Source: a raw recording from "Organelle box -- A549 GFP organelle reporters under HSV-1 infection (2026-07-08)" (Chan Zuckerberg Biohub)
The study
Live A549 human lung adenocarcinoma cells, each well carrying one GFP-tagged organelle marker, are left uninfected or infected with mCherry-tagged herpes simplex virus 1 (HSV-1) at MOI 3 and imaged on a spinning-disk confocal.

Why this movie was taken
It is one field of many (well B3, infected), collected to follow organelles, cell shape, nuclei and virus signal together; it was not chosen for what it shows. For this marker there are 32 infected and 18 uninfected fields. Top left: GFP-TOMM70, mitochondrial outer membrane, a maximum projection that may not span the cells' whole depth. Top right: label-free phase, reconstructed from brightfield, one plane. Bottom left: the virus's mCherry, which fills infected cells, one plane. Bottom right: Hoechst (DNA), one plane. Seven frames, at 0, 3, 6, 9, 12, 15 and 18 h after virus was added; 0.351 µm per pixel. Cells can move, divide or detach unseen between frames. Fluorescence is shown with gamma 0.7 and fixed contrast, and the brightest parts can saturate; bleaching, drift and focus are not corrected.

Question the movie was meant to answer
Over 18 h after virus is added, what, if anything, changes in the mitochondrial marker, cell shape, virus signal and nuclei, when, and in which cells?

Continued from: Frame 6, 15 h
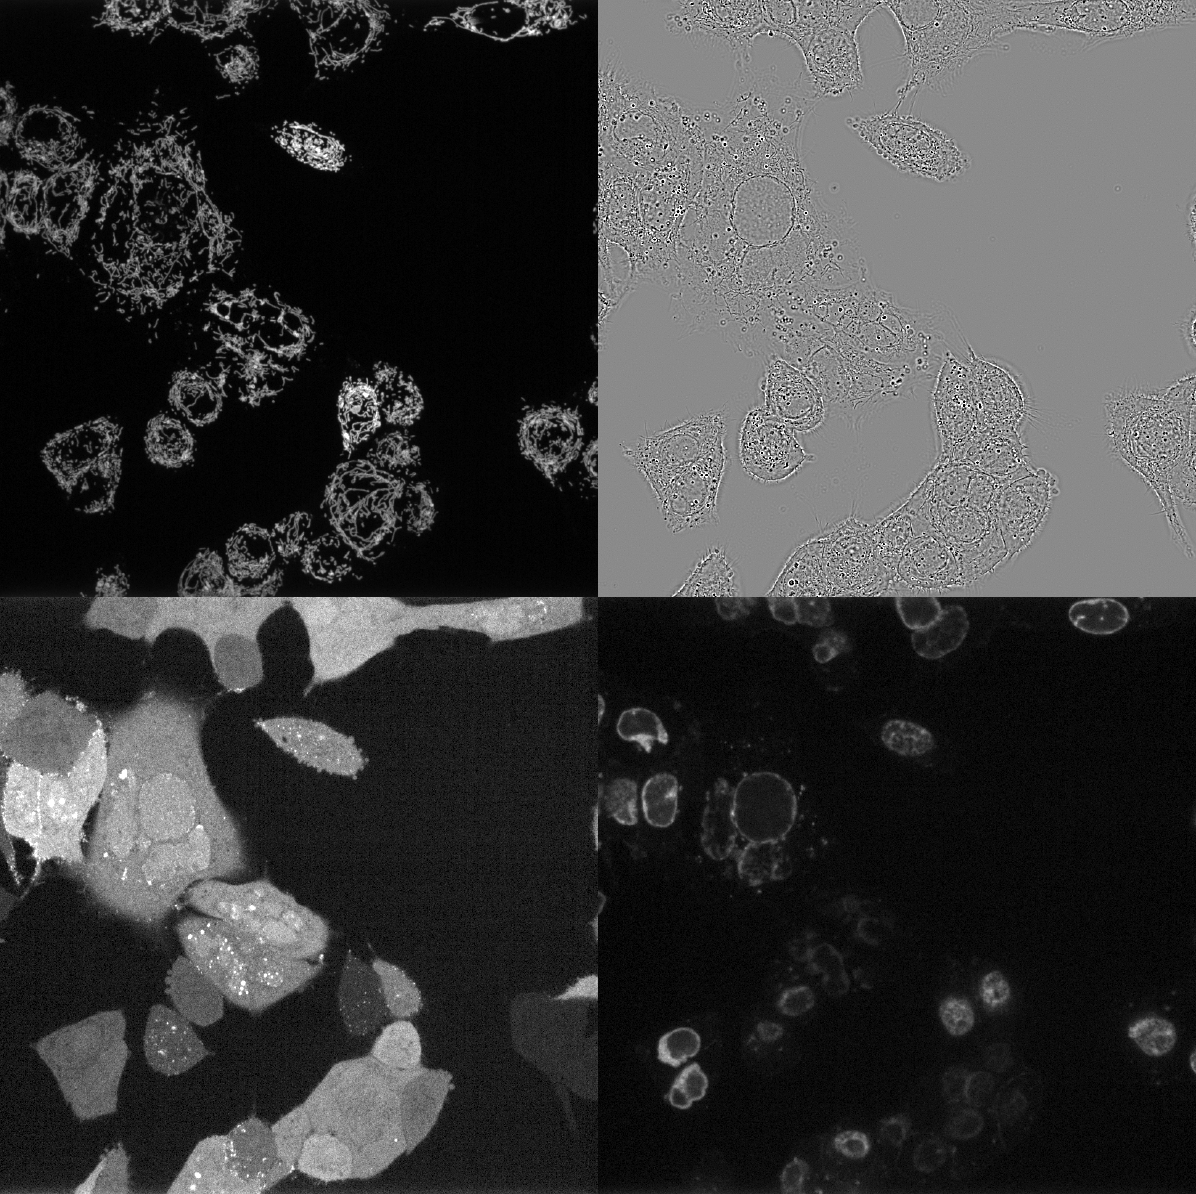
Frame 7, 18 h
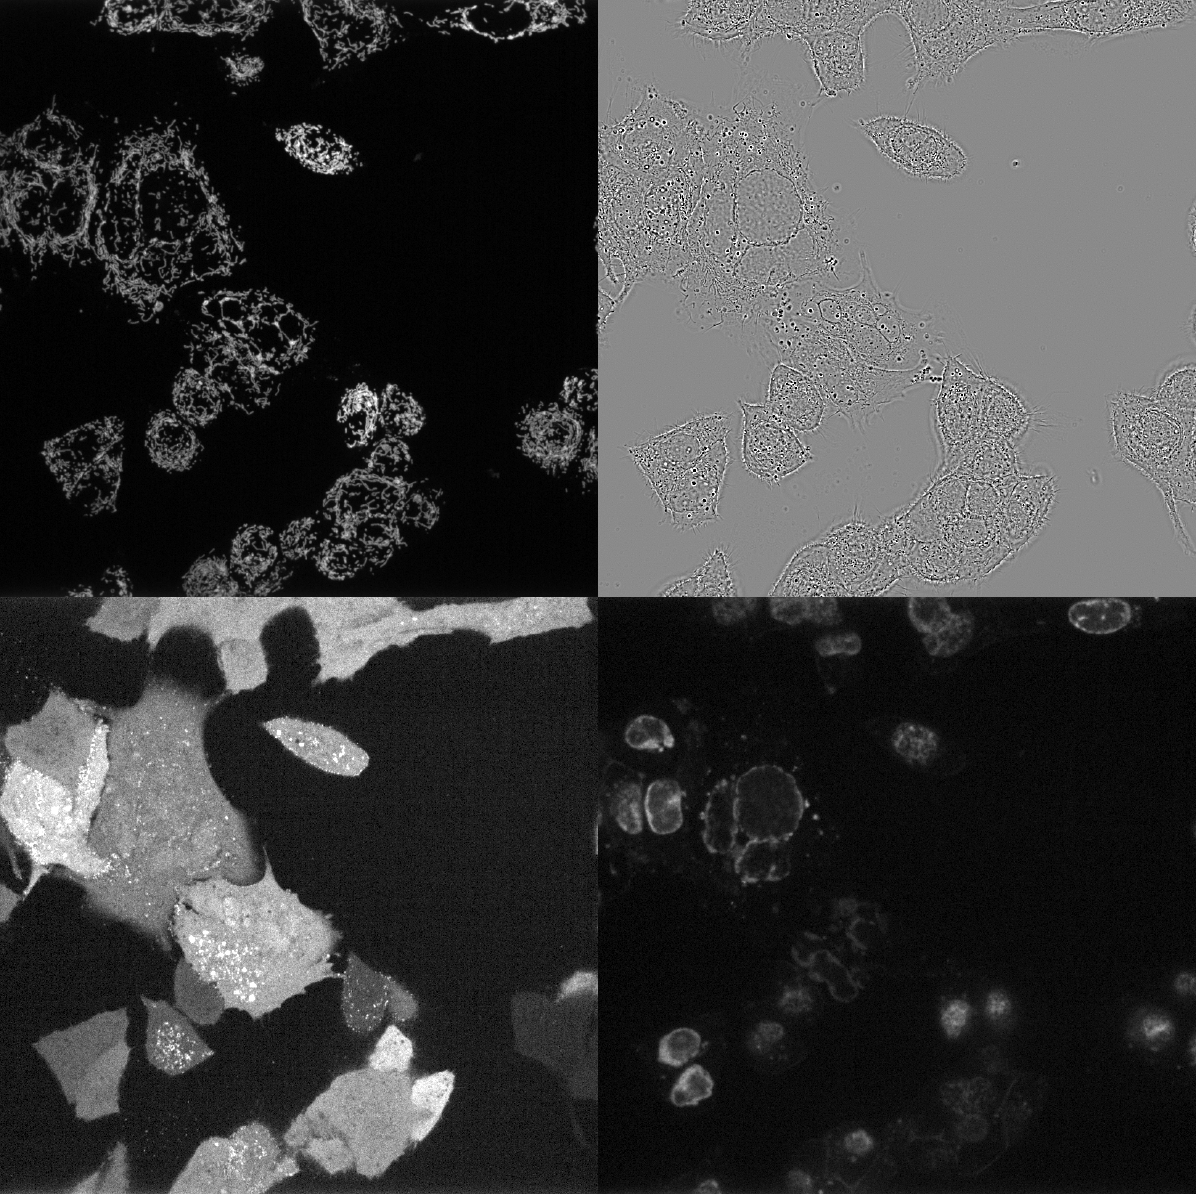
Infected cells are probably still merging. Only a short slit remains of the cleft between the petal-nucleus cells and mCherry is now even across both, which completes the levelling begun by 15 h and makes fusion more likely, although large puncta stay on one side. The bright left-island pair has lost its dividing line, and its separate mitochondrial rings now look like one array. A lower focal plane could hide such borders, and it probably also explains why nuclei in the earlier fused-looking body no longer stand out in mCherry. Sharp steps persist elsewhere, including between the lower-left cells.

Mitochondria are reorganising too: the multinucleate lower-island body has lost most of its long cables to shorter pieces, while the fused-looking body's gather peripherally, leaving fewer over its nuclei. Cytoskeletal remodelling or altered fission and fusion could cause this.

mCherry rises sharply in the lower island's edge cell, and puncta multiply in the spindle and small lower cells. The knobbly borders have smoothed, so the probable blebbing was transient. Most infected cells remain attached at 18 h, without widespread lysis.

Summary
HSV-1 turns the nucleus into a site of viral DNA replication and also remodels the cytoplasm. At 0 h cells showed no mCherry, most mitochondria formed threads around the nucleus, and two cells were in mitosis. Both had apparently divided by 3 h, still without reporter signal, and no mitotic figure was seen afterwards. By 6 h a few cells, mostly in the upper left, expressed viral genes faintly, and one nucleus showed a Hoechst rim around a darker interior, probably chromatin displaced by replication compartments. Expression was widespread by 9 h and in nearly every cell by 12 h, at very unequal levels. Rims or cavities appeared in many nuclei from 9 h and deepened to 15 h. The early-expressing cell and two sister nuclei from one division shared one mCherry-filled body by 9 h, two of these nuclei perhaps by 6 h. A multinucleate lower-island body was evident by 12 h, and two more pairs levelled their mCherry by 15 to 18 h. Virus-driven fusion is the likely cause. Mitochondria diverged: the spindle cell's long threads became short pieces by 12 h, while the lower-island body's went from short at 9 h to long cables at 15 h and shorter again by 18 h. Most cells remained attached at 18 h.

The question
The movie answers it partly. Viral expression is clearest: absent at 0 and 3 h, in a few cells at 6 h, widespread at 9 h and nearly universal by 12 h. Nuclear reorganisation starts in the large early-expressing cell (6 to 9 h) and reaches the lower-left cells at 9 to 12 h despite modest mCherry. Two uninfected fields keep evenly textured or nucleolus-spotted nuclei and go on dividing, although their Hoechst dims too, so dimming alone is not viral. Cell cover falls from about 57% at 3 h to 48% at 18 h here, while it rises in three uninfected fields, so lost spreading and division probably reflect infection. Mitochondria shorten most clearly in the spindle cell at 12 h, but not in step with mCherry. Across the field they lengthen at 3 h and shorten later, ending no more fragmented than in uninfected fields, so a general fragmentation is not shown. Blebbing also occurs in uninfected cells. Three-hour gaps and focal changes leave mitochondrial causes unresolved.

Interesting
1. Nuclei in the fused-looking body kept different states. The largest was an almost empty, rimmed circle at 9 h and widened from about 20 to 26 µm by 18 h, while its two neighbours still held textured chromatin at 9 h and became rimmed later. Replication may be set by each nucleus's own viral genomes, not shared cytoplasm, or the neighbours may simply have joined later. Confidence is moderate; label ICP8 or viral DNA, and confirm fusion with a membrane dye.

2. The lower-island body's mitochondria lengthened into cables between 9 and 15 h as mCherry rose, the opposite of the spindle cell. Other work finds elongated, branched mitochondria in HSV-1-infected cells [PMC9262197], so the spindle cell may be the exception. Confidence is moderate, because focus varies; use full-depth stacks and follow single cells more often.

3. The elongated cell's nucleus had a sharp rim at 9 h but looked compact and textured from 12 h, and its mCherry was slightly dimmer at 18 h than at 15 h. Rounding out of the focal plane is likeliest; stalled infection or leakage are alternatives. Confidence is low; z-stacks and a permeability dye would distinguish them.

